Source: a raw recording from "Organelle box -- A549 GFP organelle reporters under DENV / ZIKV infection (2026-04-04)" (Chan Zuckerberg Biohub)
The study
Live human A549 lung adenocarcinoma cells, each well carrying one GFP-tagged organelle marker, were imaged in 3D every 6 h on a spinning-disk confocal under three conditions: uninfected, Dengue virus or Zika virus, generally one well each.

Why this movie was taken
It is one of nine fields of the Zika virus well (D3) with this marker, part of a systematic collection and not chosen for what it shows. Companion fields come from the Dengue (D2) and uninfected (D1) wells, with the same layout and fixed contrast. Left, grey: GFP-tagged EDC4, a P-body marker, as the archive's maximum projection, which may not span the cells' whole depth; gamma 0.7, the brightest parts can saturate. Right, grey: label-free phase of the same field, one plane. Scale 0.352 µm per pixel. Five frames, at 0, 6, 12, 18 and 24 h after the first; filming began a few hours after virus was added, exact delay and dose not given. No channel reports which cells are infected. Cells can move, divide or detach unseen between frames. Bleaching, drift and focus are uncorrected. Fields of one well may overlap and are not independent replicates.

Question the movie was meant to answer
Do the EDC4 signal and the cells' appearance change over 24 h in the Zika virus well, and if so how and when, compared with the uninfected and Dengue wells?

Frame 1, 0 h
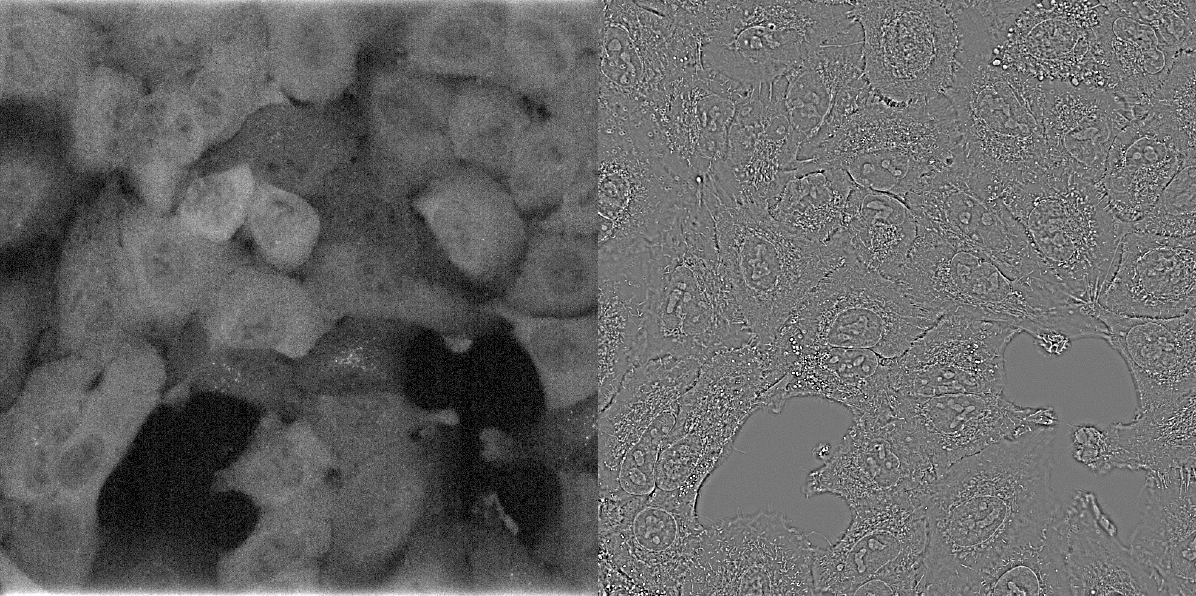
These A549 cells, epithelial-like lung adenocarcinoma cells, carry GFP on EDC4, the scaffold that helps the DCP2-DCP1 complex remove mRNA caps before XRN1 degrades the transcript. EDC4 normally exchanges between a dissolved cytoplasmic pool and P-bodies, small condensates of untranslated mRNA and decay proteins. Zika brings a capped positive-strand RNA that is translated in the cytoplasm and copied on remodelled ER. In other work, folded elements near the 3' end of flavivirus RNA stall XRN1, leaving fragments that inhibit it, and P-bodies can be disrupted during infection [PMC3939463], so the experiment asks whether EDC4 condensation or cell health changes over the next day.

At this first time point most GFP-EDC4 appears dissolved: it fills the cytoplasm, nuclei are often slightly dimmer, and only a few cells show small clustered puncta, probably P-bodies, most clearly in dim cells bordering the gaps. Faint P-bodies in brighter cells could be hidden by their diffuse signal and the noise. Neighbouring cells differ in brightness, probably through expression level or thickness.

The cells form a nearly continuous, spread sheet with intact nuclei and clear nucleoli. A few rounded or shrunken cells or fragments sit at the gaps, but without an infection marker these cannot be blamed on virus. There is no widespread cytopathic effect yet.

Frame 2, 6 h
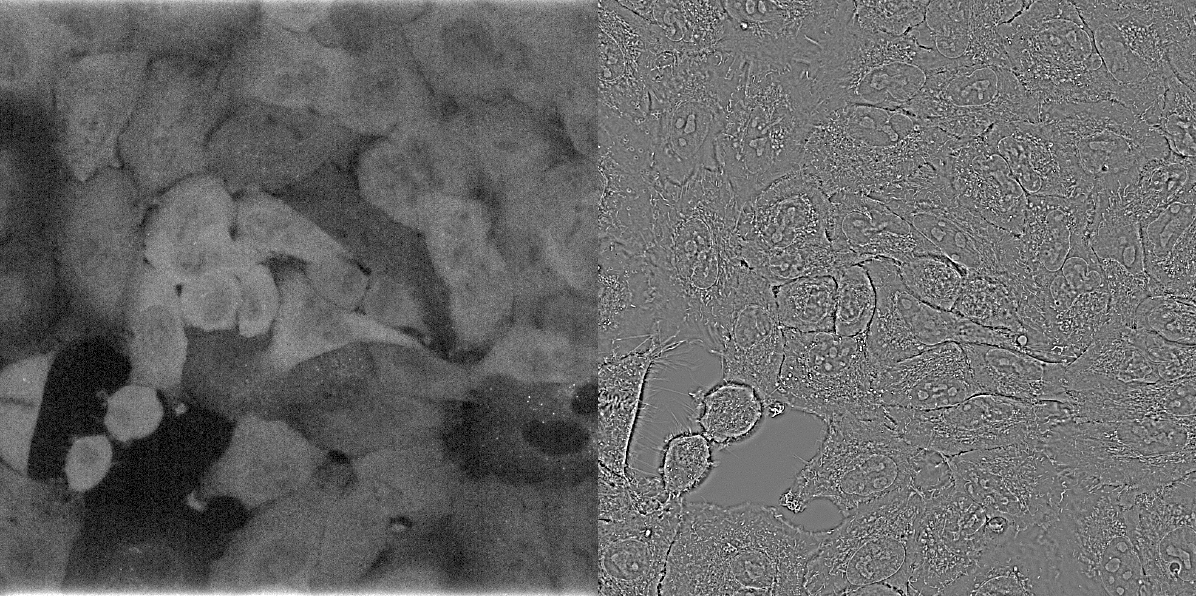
Over these six hours the monolayer mainly rearranged, with no general shift of EDC4 into or out of P-bodies. Cells have spread or crawled until the right-hand gap, about 1,250 µm² of bare substrate at 0 h, is closed, while beside the left gap a cell border lies farther back and trails thin fibres over bare substrate, probably retraction fibres left as that cell pulled away. Such motility shows that the sheet is still adherent and active.

Two compact, rounded cells now touch each other in the left gap. They keep their GFP-EDC4 and have mostly smooth outlines, and at least one shows a dimmer nucleus, so they could be recently divided daughters that have not yet respread. Loosely attached or early dying cells are alternatives, as no division was seen.

GFP-EDC4 remains mostly diffuse. The puncta cluster beside the left gap is no longer distinct, yet a dim cell spread over the former right-hand gap has several, and it may be the dim punctate cell that bordered that gap at 0 h. P-body visibility therefore still varies between cells. Most nuclei and nucleoli look intact, without widespread cytopathic effect.

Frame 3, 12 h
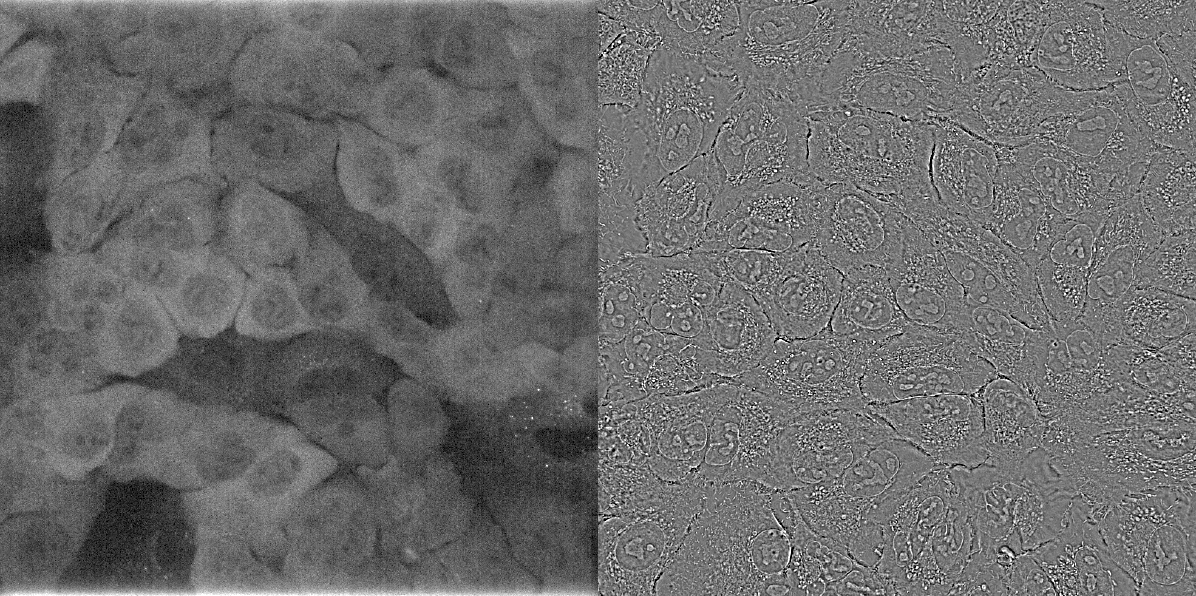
The sheet has closed its remaining left-hand gap, and these A549 cells look healthy and motile rather than cytopathic. Where bare substrate lay at 6 h, phase now shows spread cells with borders and nuclei; the darkest patch left in GFP-EDC4 there is a flat, weakly fluorescent cell, not a hole. No rounded pair remains. The two cells probably flattened and joined the sheet, which would favour recent division or temporary rounding over death, but detachment between frames cannot be excluded.

GFP-EDC4 stays mainly cytoplasmic and diffuse. Many nuclei now stand out as dimmer areas, perhaps because cell shape or the captured depth changed, so this is not clear evidence of nuclear export. The dim cell on the right, probably the one seen with puncta at 6 h, has a more distinct cluster beside its nucleus, consistent with P-bodies, and another dim cell near the centre shows fine puncta. With so few such cells, there is no field-wide P-body gain or loss to credit to Zika.

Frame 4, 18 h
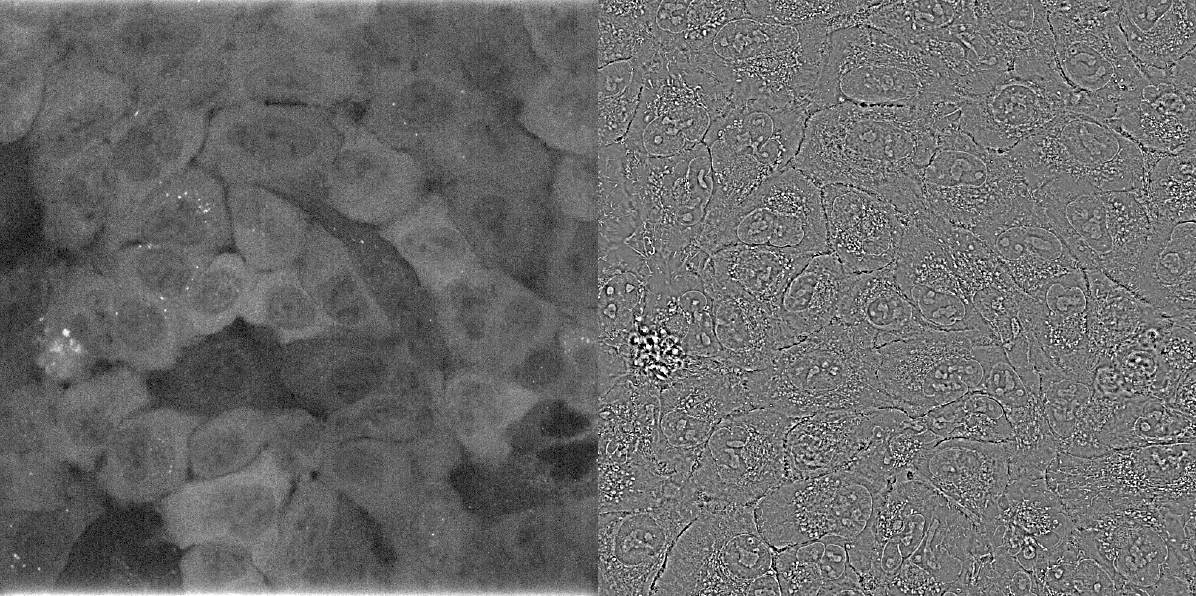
Two things change: GFP-EDC4 now shows bright puncta in more cells, and one cell appears to be dying. Small sharp foci lie around the nuclei or near the borders of several cells left of centre, with others scattered elsewhere and a few in a cell at the right edge. One moderately bright cell, recognisable by its two-lobed nucleus, had only two faint foci at 12 h and now has about eleven, clustered beside that nucleus. These are probably P-bodies, formed as EDC4 joins mRNA-decay condensates. Its diffuse signal fell only slightly, so unmasking alone is a weak explanation, although a better captured depth could still reveal existing foci, and some border foci could be debris. Most EDC4 remains diffuse, and the dim right-hand cell's earlier cluster is no longer clear, so the gain is patchy.

At the left, a cell has collapsed into a granular, blebbed mass, suggesting apoptosis. Its bright EDC4 clumps probably reflect compacted or aggregated cytoplasm, or autofluorescence, rather than ordinary P-bodies. A second vesiculated patch in phase at the right lies over a dim cell without comparable EDC4 clumps and may be another stressed cell; the right-edge cell with foci is its neighbour. Neighbours keep intact nuclei and borders. Zika could contribute, but uninfected cells also die sporadically, so this single collapse cannot be assigned to the virus.

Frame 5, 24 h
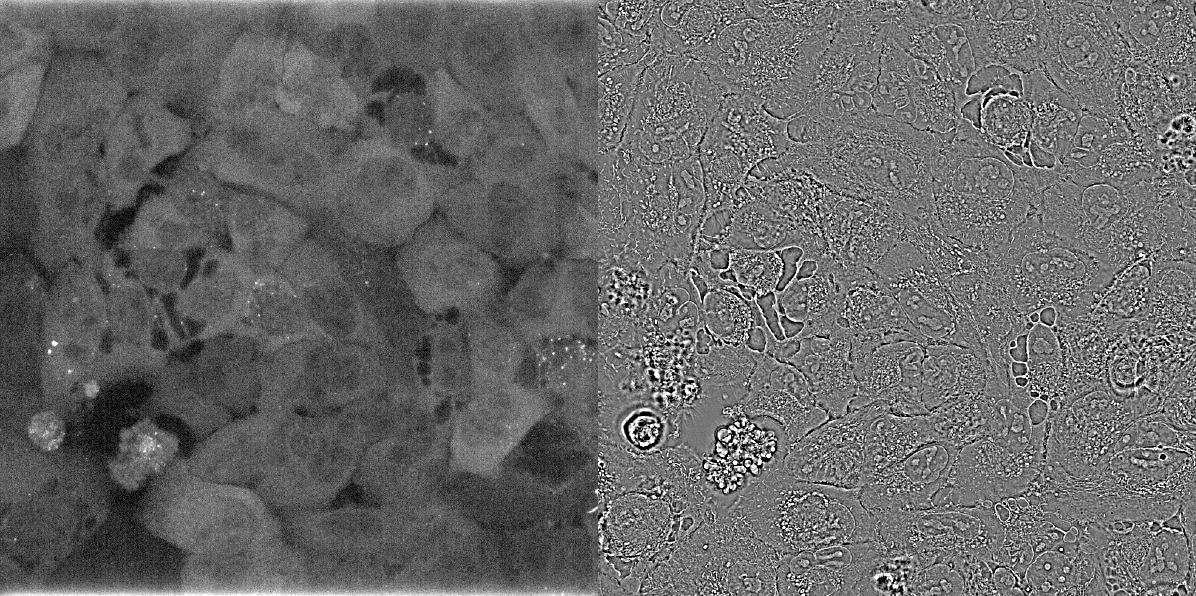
The sheet is now losing integrity locally: more cells are dying and neighbours are pulling apart. At lower left, where cells with intact nuclei lay at 18 h, one or two cells have collapsed into a blebbed mass beside newly bare substrate, probably by apoptosis, with a smaller rounded cell or fragment nearby. The mass keeps bright, clumped GFP-EDC4, whereas the earlier dying cell is now phase-granular debris with only a few bright specks, perhaps because its contents leaked out. Further debris lies at the left, upper right and bottom edges.

Sharp EDC4-poor pockets line several cell borders. Thin parallel fibres span some of those left of centre, which favours retracted contacts there. Others, to the right of centre, form chains of smooth rounded compartments without fibres and could instead be trapped fluid or large vacuoles, as reported in other Zika-infected cells [PMC7508361].

Puncta, probably P-bodies, remain patchy: outside the dying cells the field holds about as many bright foci as at 18 h. Some persist left of centre, and many now fill a right-edge cell, probably the one that already had a few. It touches the cell that looked vesiculated, which is now rounded and still poor in EDC4. Most cells stay intact with diffuse EDC4. This timing fits emerging Zika cytopathic effect. Three uninfected fields show no comparable collapse or chains of pockets at this time, while another Zika field and a Dengue field show both, though one well per condition leaves plating and imaging differences possible.

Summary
EDC4 scaffolds the mRNA-decapping machinery and moves between a dissolved cytoplasmic pool and P-bodies, where untranslated mRNA and decay proteins condense. Zika virus could disturb this balance because its RNA is translated in the same cytoplasm and its folded 3' end stalls XRN1, leaving fragments that inhibit it; other flavivirus infections have been reported to disrupt P-bodies [PMC3939463].

At 0 h nearly all GFP-EDC4 was diffuse, with puncta in only a few, mostly dim cells. Between 0 and 12 h the A549 cells spread and crawled, closing one gap by 6 h and the other by 12 h. Two rounded cells at 6 h were gone at 12 h, perhaps daughters that respread. Diffuse EDC4 persisted, and P-body-like puncta stayed confined to a few cells. By 18 h more cells carried bright puncta, including one cell followed from two faint foci to about eleven, and one cell had collapsed into a granular mass, probably dying. By 24 h that cell was debris, one or two more had blebbed beside newly bare substrate, EDC4-poor pockets lined several borders and puncta remained patchy. Most cells still had intact nuclei and diffuse EDC4.

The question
Yes, in this field both change, late and locally. Frames at 0, 6 and 12 h show a viable, closing sheet with rare puncta; 18 h shows more punctate cells and the first clear collapse; 24 h shows further death and pockets. Outside dying cells, bright EDC4 foci numbered about 20 through 12 h, then 45 at 18 h and 48 at 24 h. There is no uniform conversion of diffuse EDC4 into P-bodies, or loss of it.

Compared with the other wells, the change in cell appearance is the clearer difference. Three uninfected fields filled their gaps and showed no blebbed collapse or comparable chains of pockets at 24 h. A second Zika field also had collapsed cells by 18 h, with more death and pockets at 24 h. One Dengue field showed two granular dying masses and pockets at 24 h but fewer, so these changes are not unique to Zika. Decline at around 24 h after infection has been reported for Zika-infected A549 cells [PMC9431523]. The EDC4 difference is weaker: total foci also rose late in the second Zika field, partly in one very large cell that was punctate from the start, and rose only slightly in the Dengue field. They fell in two uninfected fields and drifted up in the third, where a few dim cells accounted for most. Dim cells full of bright P-body-like foci occur without virus, so puncta alone do not mark infection. With one well per condition, few fields sampled, unidentified infected cells, variable density and six-hour gaps, the contrast is suggestive and does not prove that Zika caused it. Focus, projection depth and bleaching could also alter foci counts.

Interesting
1. At 24 h, smooth EDC4-poor pockets surround a few compact cells. Fibres cross some, favouring retracted contacts, while others form chains of rounded compartments that could be trapped fluid or large vacuoles like those in Zika-induced, paraptosis-like death [PMC7508361]. Similar pockets in the Dengue field argue against a Zika-only process. Membrane and ER markers, extracellular dextran and viral E or NS3 staining would separate these.

2. At 24 h many puncta fill a right-edge cell touching one that looked vesiculated at 18 h and is now rounded. The puncta are in the neighbour, which probably already had a few at 18 h; the vesiculated cell stays poor in EDC4. A dying cell might stress its neighbour, or both might be infected at different stages; confidence is low. Imaging every 10–20 minutes with a live infection reporter, then DCP1A and G3BP1 staining, would test order and identity.

3. Through 12 h, puncta were clearest in weakly fluorescent cells, as in uninfected fields; at 18 h a moderately bright cell gained them while its diffuse signal barely fell. Masking by diffuse signal may explain the first pattern but hardly the second. Confidence is moderate; endogenous DCP1A staining plotted against GFP per cell would test it.

